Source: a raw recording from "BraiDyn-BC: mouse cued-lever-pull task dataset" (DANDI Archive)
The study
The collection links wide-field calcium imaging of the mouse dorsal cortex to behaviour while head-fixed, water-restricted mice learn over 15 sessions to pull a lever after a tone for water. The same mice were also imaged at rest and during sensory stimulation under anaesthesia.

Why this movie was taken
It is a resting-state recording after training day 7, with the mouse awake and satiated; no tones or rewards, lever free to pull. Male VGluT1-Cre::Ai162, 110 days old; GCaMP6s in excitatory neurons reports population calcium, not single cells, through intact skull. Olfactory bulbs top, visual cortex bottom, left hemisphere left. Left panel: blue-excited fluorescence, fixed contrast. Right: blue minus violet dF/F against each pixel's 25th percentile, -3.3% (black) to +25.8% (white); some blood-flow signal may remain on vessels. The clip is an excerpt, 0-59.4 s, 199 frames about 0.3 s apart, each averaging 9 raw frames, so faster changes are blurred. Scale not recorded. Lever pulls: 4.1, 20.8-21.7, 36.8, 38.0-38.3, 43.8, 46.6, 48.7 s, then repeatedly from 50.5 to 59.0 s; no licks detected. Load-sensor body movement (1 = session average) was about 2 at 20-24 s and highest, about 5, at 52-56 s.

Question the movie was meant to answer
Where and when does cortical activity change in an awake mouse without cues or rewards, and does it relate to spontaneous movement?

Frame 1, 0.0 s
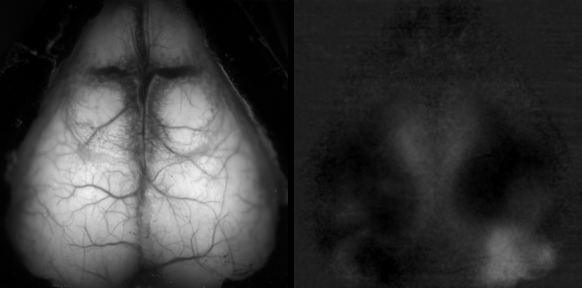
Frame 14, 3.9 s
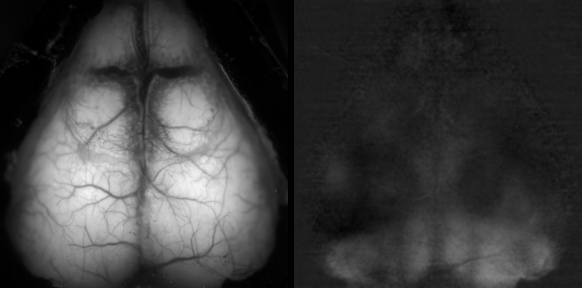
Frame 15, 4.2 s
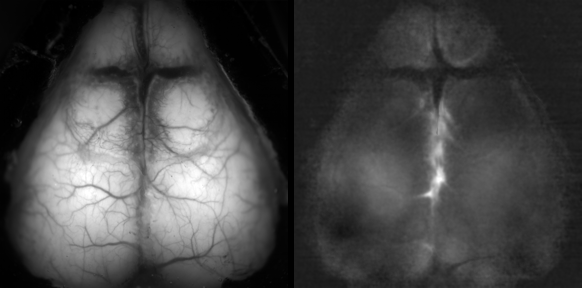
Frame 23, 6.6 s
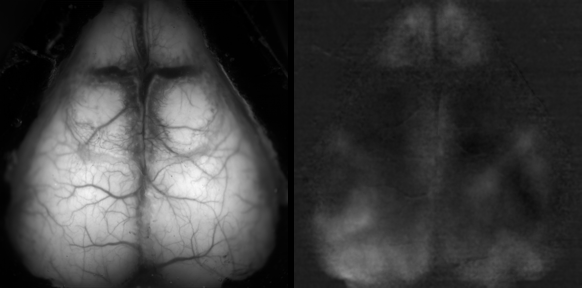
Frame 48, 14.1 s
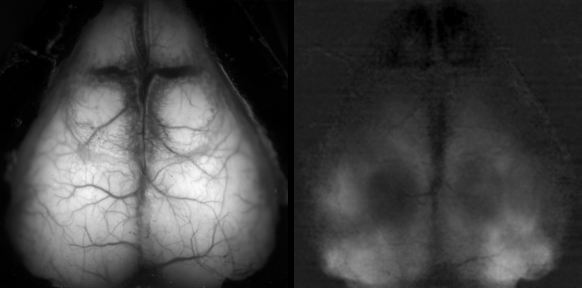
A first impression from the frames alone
The two visual cortices act separately and sometimes in opposition. Frames: right visual cortex is active while left is at or below baseline at 0.0, 27.0, 30.9 and about 48 s; left leads at 11.7 s and is active with right low near 35.1 s. At 27.0 s the left low zone is compact and sharply bounded while its counterpart is bright. Established: spontaneous widefield activity is usually strongly mirror-symmetric through callosal and shared thalamic drive, as limb-trunk cortex mostly is here. Inference: independent input to each eye, monocular eye movement or an eye difference in this mouse, or separate thalamic drive. The notes report lower left-right correlation in this mouse on another day than in two other mice, which favours a trait of the animal or its surroundings.

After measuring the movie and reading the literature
Left and right visual cortex often disagree
In a one-minute recording of one mouse resting in the dark, patches of left and right visual cortex brightened at different times on 13 brief occasions while the limb areas of the two sides moved together; the two visual sides were only partly independent, and weaker left-right matching in part of visual cortex is already published.

What could not be tested comes first: no eye data, violet channel, atlas or full sessions were available, so every cause below is inference.

The cortex of a resting mouse usually behaves like a mirror. In this clip limb cortex does (left-right r 0.98), but medial visual cortex does not (0.60), with lateral visual cortex between (0.84). One side was clearly up while the other was at or below baseline in 28 of 199 frames, 13 episodes, six left-led and seven right-led; limb cortex had none. All six times named by the first reader hold, in blue alone as well, so blood-flow subtraction did not make them. The sharp edge at 27.0 s is partly display clipping, and part of the mismatch disappears if patches may pair with non-mirrored points (0.72-0.79).

'In opposition' holds for moments only: the sides stay positively correlated after nonvisual activity is removed (0.38). Movement does not predict the mismatch.

Does it repeat? Discrete opposition recurs in one of two other clips of this mouse (r 0.45); the second shows only a lower correlation (0.78) with three opposition frames, no more than others. Three clips of three other mice give 0.92-0.94. That suggests, but with six one-minute excerpts cannot establish, an animal trait.

Why is this mouse different? Two things differ. Its shared bilateral signal is weaker, which explains more of the drop (0.92 to 0.76 on its own), and its one-sided visual signal is somewhat larger (0.92 to 0.87 on its own). Windows matched for shared signal still leave this mouse less symmetric, and the excess is in visual, not limb or motor, areas. Against a purely visual trait, its whole-cortex median correlation is also a little lower (0.88-0.92 against 0.96-0.97).

The first reader's favoured cause, separate input to each eye, is weakened but not excluded: imaging was in darkness with eyes shielded from excitation. Saccade signals reach mouse V1 without retinal input (PMC9534749), but their hemispheric pattern is unknown here.

The passages read in the source paper do not report this. The general finding is in print: Shimaoka et al. 2019 (PMC6510533) found ongoing activity largely bilateral, strongly in S1, and less so than expected in monocular V1. Our lowest-correlation point was medial in six of six movies, near where monocular V1 should lie, though sometimes at the curved rear edge. I judge this a real new case of a known kind. The possible animal difference is what remains new; the released area signals for 25 mice, with right-eye position as a regressor, would settle it.

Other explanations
None of the causes could be tested directly here.
1. Separate input to each eye (light leak, infrared LEDs, an eye difference): about 12%. For: excess difference is specific to visual areas. Against: recorded in darkness, eyes shielded from excitation, carbon-filled gaps; residual leak is not excluded.
2. Saccade-related non-visual V1 input differing between hemispheres: about 12%. For: direction-tuned V1 saccade responses survive blocking both retinas (PMC9534749). Against: that is single-neuron tuning, not a hemispheric map; about 3 saccades per minute reported there against 13 opposition episodes in our minute. Right-eye video exists in the dataset, not available here.
3. Haemodynamic, motion or display artefact as the whole effect: about 3%. Same in blue alone (0.97), limb cortex symmetric in the same frames, stable to midline shifts. Blue still contains haemodynamics.
4. Callosal or visual-pathway peculiarity of #116: about 8%. For: three #116 clips against three of others. Against: no anatomy; limb r 0.91-0.98 argues against general callosal failure.

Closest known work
Nearest opened: PMC6510533 (Shimaoka et al. 2019, eLife; matched passages): in awake mice, calcium and voltage, bilateral correlation of ongoing activity is strong in S1 and PM but 'lower than expected' in monocular V1 in all conditions. Same: method, contrast with S1, likely the same region. Differs: visual-task rig, group level. Left as new: one mouse at rest in darkness with 13 discrete opposing episodes, and a possible difference between animals.
PMC9534749 (opened): non-visual saccade responses in V1; possible driver only.
PMC8253780 (abstract only): whisking lowers interhemispheric correlation in barrel cortex; here visual r was not lower in movement.
PMC11035633 (abstract only): interhemispheric wide-field connectivity; not checked further.

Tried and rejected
Violet-subtraction artefact: rejected by blue-only check. Mirror misplacement: r stable to shifts, but non-mirrored pairing recovers part. Lag: no gain. Consistent anticorrelation: rejected. Movement as cause: no relation found. Weak shared signal as the only cause: rejected by amplitude matching, though small n and overlapping windows. Extra asymmetry as the only cause: also insufficient (swap gives 0.87). Fixed-threshold bias: scaled threshold agrees.
Could processing have made it? 9-frame averaging (0.3 s) blurs but would not desynchronise two sides of the same frame; the per-pixel 25th-percentile baseline can shift what counts as 'below baseline' but not the correlations; display clipping sharpens dark patches; mask edge and curvature could lower r at the rear. The 60-s excerpt could be unrepresentative: this is the largest untested risk for the trait claim.
Not possible: eye or saccade tests, atlas areas, violet channel, sensory-mapping session. Seven literature searches; absence is not proof.

